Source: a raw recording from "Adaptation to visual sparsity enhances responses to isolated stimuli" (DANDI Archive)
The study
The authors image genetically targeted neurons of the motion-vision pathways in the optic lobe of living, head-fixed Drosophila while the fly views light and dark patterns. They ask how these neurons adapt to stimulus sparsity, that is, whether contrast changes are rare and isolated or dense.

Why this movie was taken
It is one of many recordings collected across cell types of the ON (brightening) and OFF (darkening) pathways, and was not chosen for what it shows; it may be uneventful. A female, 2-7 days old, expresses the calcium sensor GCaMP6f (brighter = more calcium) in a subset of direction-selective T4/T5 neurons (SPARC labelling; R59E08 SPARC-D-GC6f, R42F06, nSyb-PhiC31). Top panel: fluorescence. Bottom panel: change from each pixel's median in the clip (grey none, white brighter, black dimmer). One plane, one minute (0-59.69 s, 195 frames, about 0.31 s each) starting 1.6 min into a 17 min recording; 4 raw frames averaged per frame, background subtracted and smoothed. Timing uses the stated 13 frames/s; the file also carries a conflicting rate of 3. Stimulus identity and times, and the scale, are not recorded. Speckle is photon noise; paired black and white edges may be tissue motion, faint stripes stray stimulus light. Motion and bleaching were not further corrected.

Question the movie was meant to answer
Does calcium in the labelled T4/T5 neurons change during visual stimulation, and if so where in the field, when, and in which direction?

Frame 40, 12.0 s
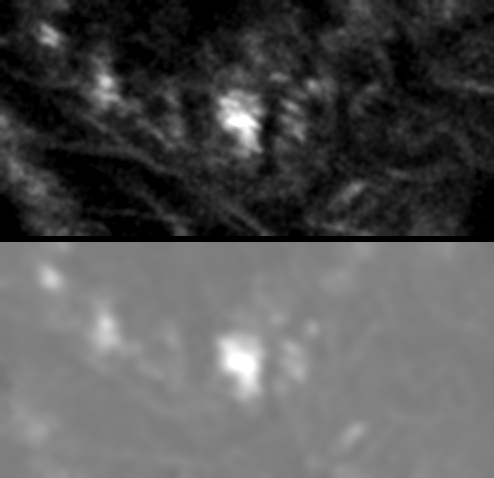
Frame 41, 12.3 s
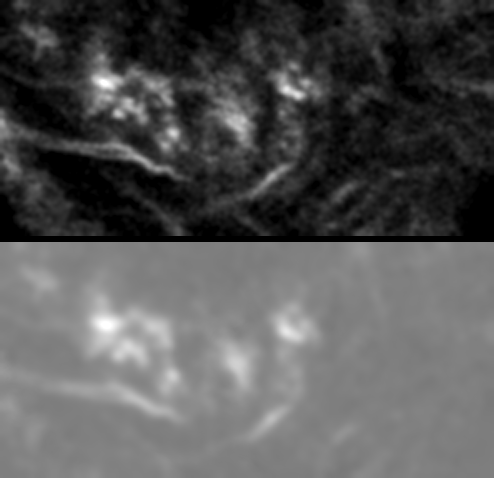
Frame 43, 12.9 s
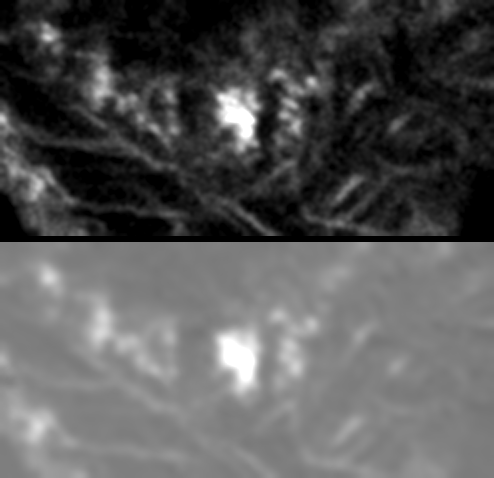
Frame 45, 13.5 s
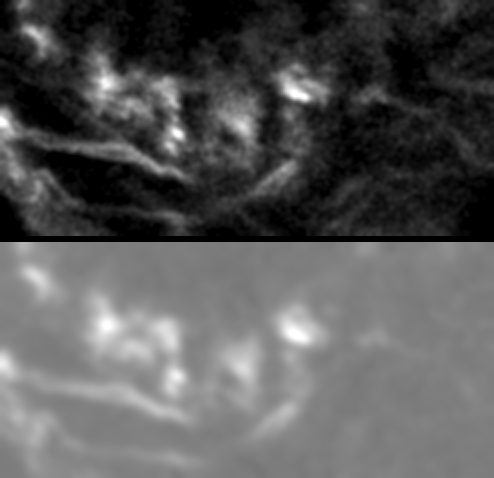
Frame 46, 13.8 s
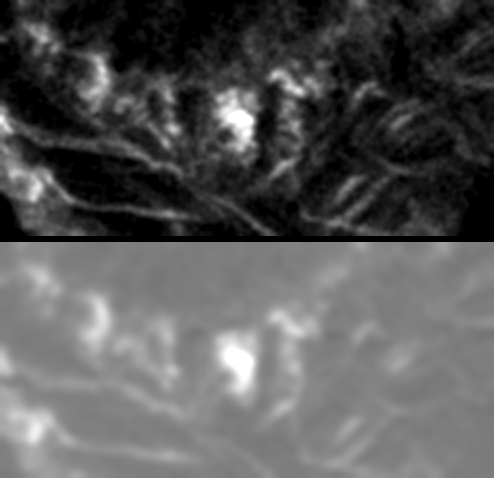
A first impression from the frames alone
Repeated episodes use the same cells but redistribute the response. Seen: contact-sheet pairs match best at about 32.3 s (12.3/44.6, 13.5/45.8, 20.3/52.6, 23.7/56.0 s), so sampling phase is similar. Still the amplitudes differ. At 44.6 and 45.8 s the edge arbor is clearly brighter than at 12.3 and 13.5 s. At 52.6 s the beaded branch, the puncta beside the tuft, the swelling and the upper hooked process exceed their level at 20.3 s, whereas the main tuft late in the episode looks weaker at 56.0 than at 23.7 s. Inference: a uniform gain change or bleaching would not raise some groups and lower others. Cell-specific adaptation or facilitation across repeats is possible and bears on the study's question. A small onset offset or a depth drift could imitate it.

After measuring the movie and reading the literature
Repeated motion bouts differ mainly in one cluster
When the fly apparently saw the same moving pattern again 32 seconds later, the same nerve-cell branches lit up in the same rhythm; one bout came back weaker almost everywhere, and the other was nearly unchanged except for one cluster that about doubled, which two pairs of bouts cannot tell from ordinary variation.

First, what could not be tested. Whether a process changes consistently with repetition needs many repeats and the stimulus log; the clip has two bout pairs and no log. None of 5 other movies opened shows a repeat at this lag. Eye movement and behaviour were not recorded.

T4/T5 neurons carry calcium signals that follow a moving pattern cycle by cycle. Here bouts of about 4 s with a rhythm near 1 Hz recur about every 8 s. Two of 2 comparable pairs return 32 s later with the same map (r 0.96) and, where measurable, the same phase. That the fly saw the same drifting pattern twice is an inference.

The first reader compared single frames and saw a redistribution. Averaging each process over four phase-matched cycles changes that. The first pair is mostly a loss: gain 0.79, 0 of 14 responding regions up in every cycle, 10 down. The loss is uneven, but the left arbor said to be brighter is so in one frame pair only. The comparison is also unfair, because the first bout follows another strong response without a rest.

The second pair is nearly unchanged (gain 0.92). One cluster, the puncta beside the tuft, rises about 1.9-fold in 4 of 4 cycles; 6 of 16 regions fall slightly in every cycle. Beaded branch and swelling do not change on average; the upper hook and vertical process rise in 3 of 4 cycles. So only one of the reader's four brighter structures is secure, although the weaker claim that some processes rise while others fall survives.

The puncta change is not explained by sampling phase or lateral shift. Depth drift is unlikely: local structure matches at 0.90 just before the two bouts, and the puncta were already bright before the first of them; it is not excluded.

Ordinary variability is the best account. Large block departures between B bouts are as common as between cycles of a single bout, and departures are larger where a stimulus drives a block weakly. Both tests have limits: cycles share a time course, weak signals are noisier, and neighbouring blocks are correlated. The constancy of the puncta change over 4 cycles speaks against independent cycle noise, so a slow state change, eye position, or true facilitation stays possible; one cluster in one pair cannot separate them.

The source abstract does not treat this and its text was unavailable. The nearest paper opened reports averaged T4/T5 responses to gratings. What remains new is one unreplicated event. The full 17 min recording with its stimulus log would settle it.

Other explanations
1) Cell-specific facilitation or adaptation (reader), about 10%. For: puncta up in 4/4 cycles while most neighbours hold. Against: 1 cluster, 1 pair; no stimulus log; the same box falls from A1 to A2 (0/4 up), though the pixel pattern there differs (r about 0.7). The test, sign consistency over many repeats, cannot be run on one minute. 2) Eye or behavioural state, about 13%. For: retinal movements shift Drosophila receptive fields (PMC10103069). Against: puncta phase unchanged (0 +- 16 deg); a shift across the motion axis would not show. Not recorded. 3) Depth drift, about 10%. For: quiet structure over the whole field falls to 0.84-0.91 and right fibres reach 0.77 late. Against: structure around the puncta is r 0.90 between the windows just before B1 and B2, and 0.95 between quiet periods (split-half 0.96-0.98); puncta reached 1850 raw units at frames 27-37, before B1 (1174), D 1754, B2 1699; registration does not alter the ratio (1.82 raw, 1.85 registered). 4) Sampling phase with 0.31 s frames: accounts for the swelling, beaded branch, left arbor and much of the late tuft differences; not for puncta or the A loss. 5) Bleaching, under 5%: quiet field level 241, 236, 248. 6) Stimuli not identical, about 5%.

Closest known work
Nearest opened: PMC10522332. Same: T4/T5 calcium during drifting gratings, sustained for the presentation; it cites earlier work on contrast gain adaptation. Differs: the passages read show cell-averaged responses, not repeats of single processes. What is left as new: one unreplicated cluster doubling between two repeats. PMC10103069 (opened): retinal muscles shift receptive fields; other cell types. PMC8769539 (opened): T4/T5 tuning after averaging repetitions; passages read give no per-process repeat variability. PMC8371135 and PMC5582866: abstracts only; receptive fields and tuning, no repeat comparison mentioned.

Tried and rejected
Single-frame pairing at integer lag 105 (0.1-0.3 frame off; replaced by phase-matched cycle averages). Paired t values over 4 cycles are no longer used as evidence: cycles are not independent and about 30 comparisons were made. Residual calcium as sole cause of the A loss (weak). Onset offset for the puncta. Image shift. The opposite change of the puncta box in A as an argument against depth drift: dropped, since two cells may share the box. A check printed two sign conventions; only the second agrees with the lag of a check. Counting puncta and right hook as two regions: they overlap. Source of processing artefacts: the clip is one optical plane, 4 raw frames averaged, smoothed, 8-bit with gamma (inverted before measuring); only 0.03% of top-panel pixels are clipped. Averaging made the single-frame differences misleading; it cannot be the cause of a doubling that survives cycle averaging. One plane can mix overlapping processes, and the one-minute excerpt limits repeats to 2.

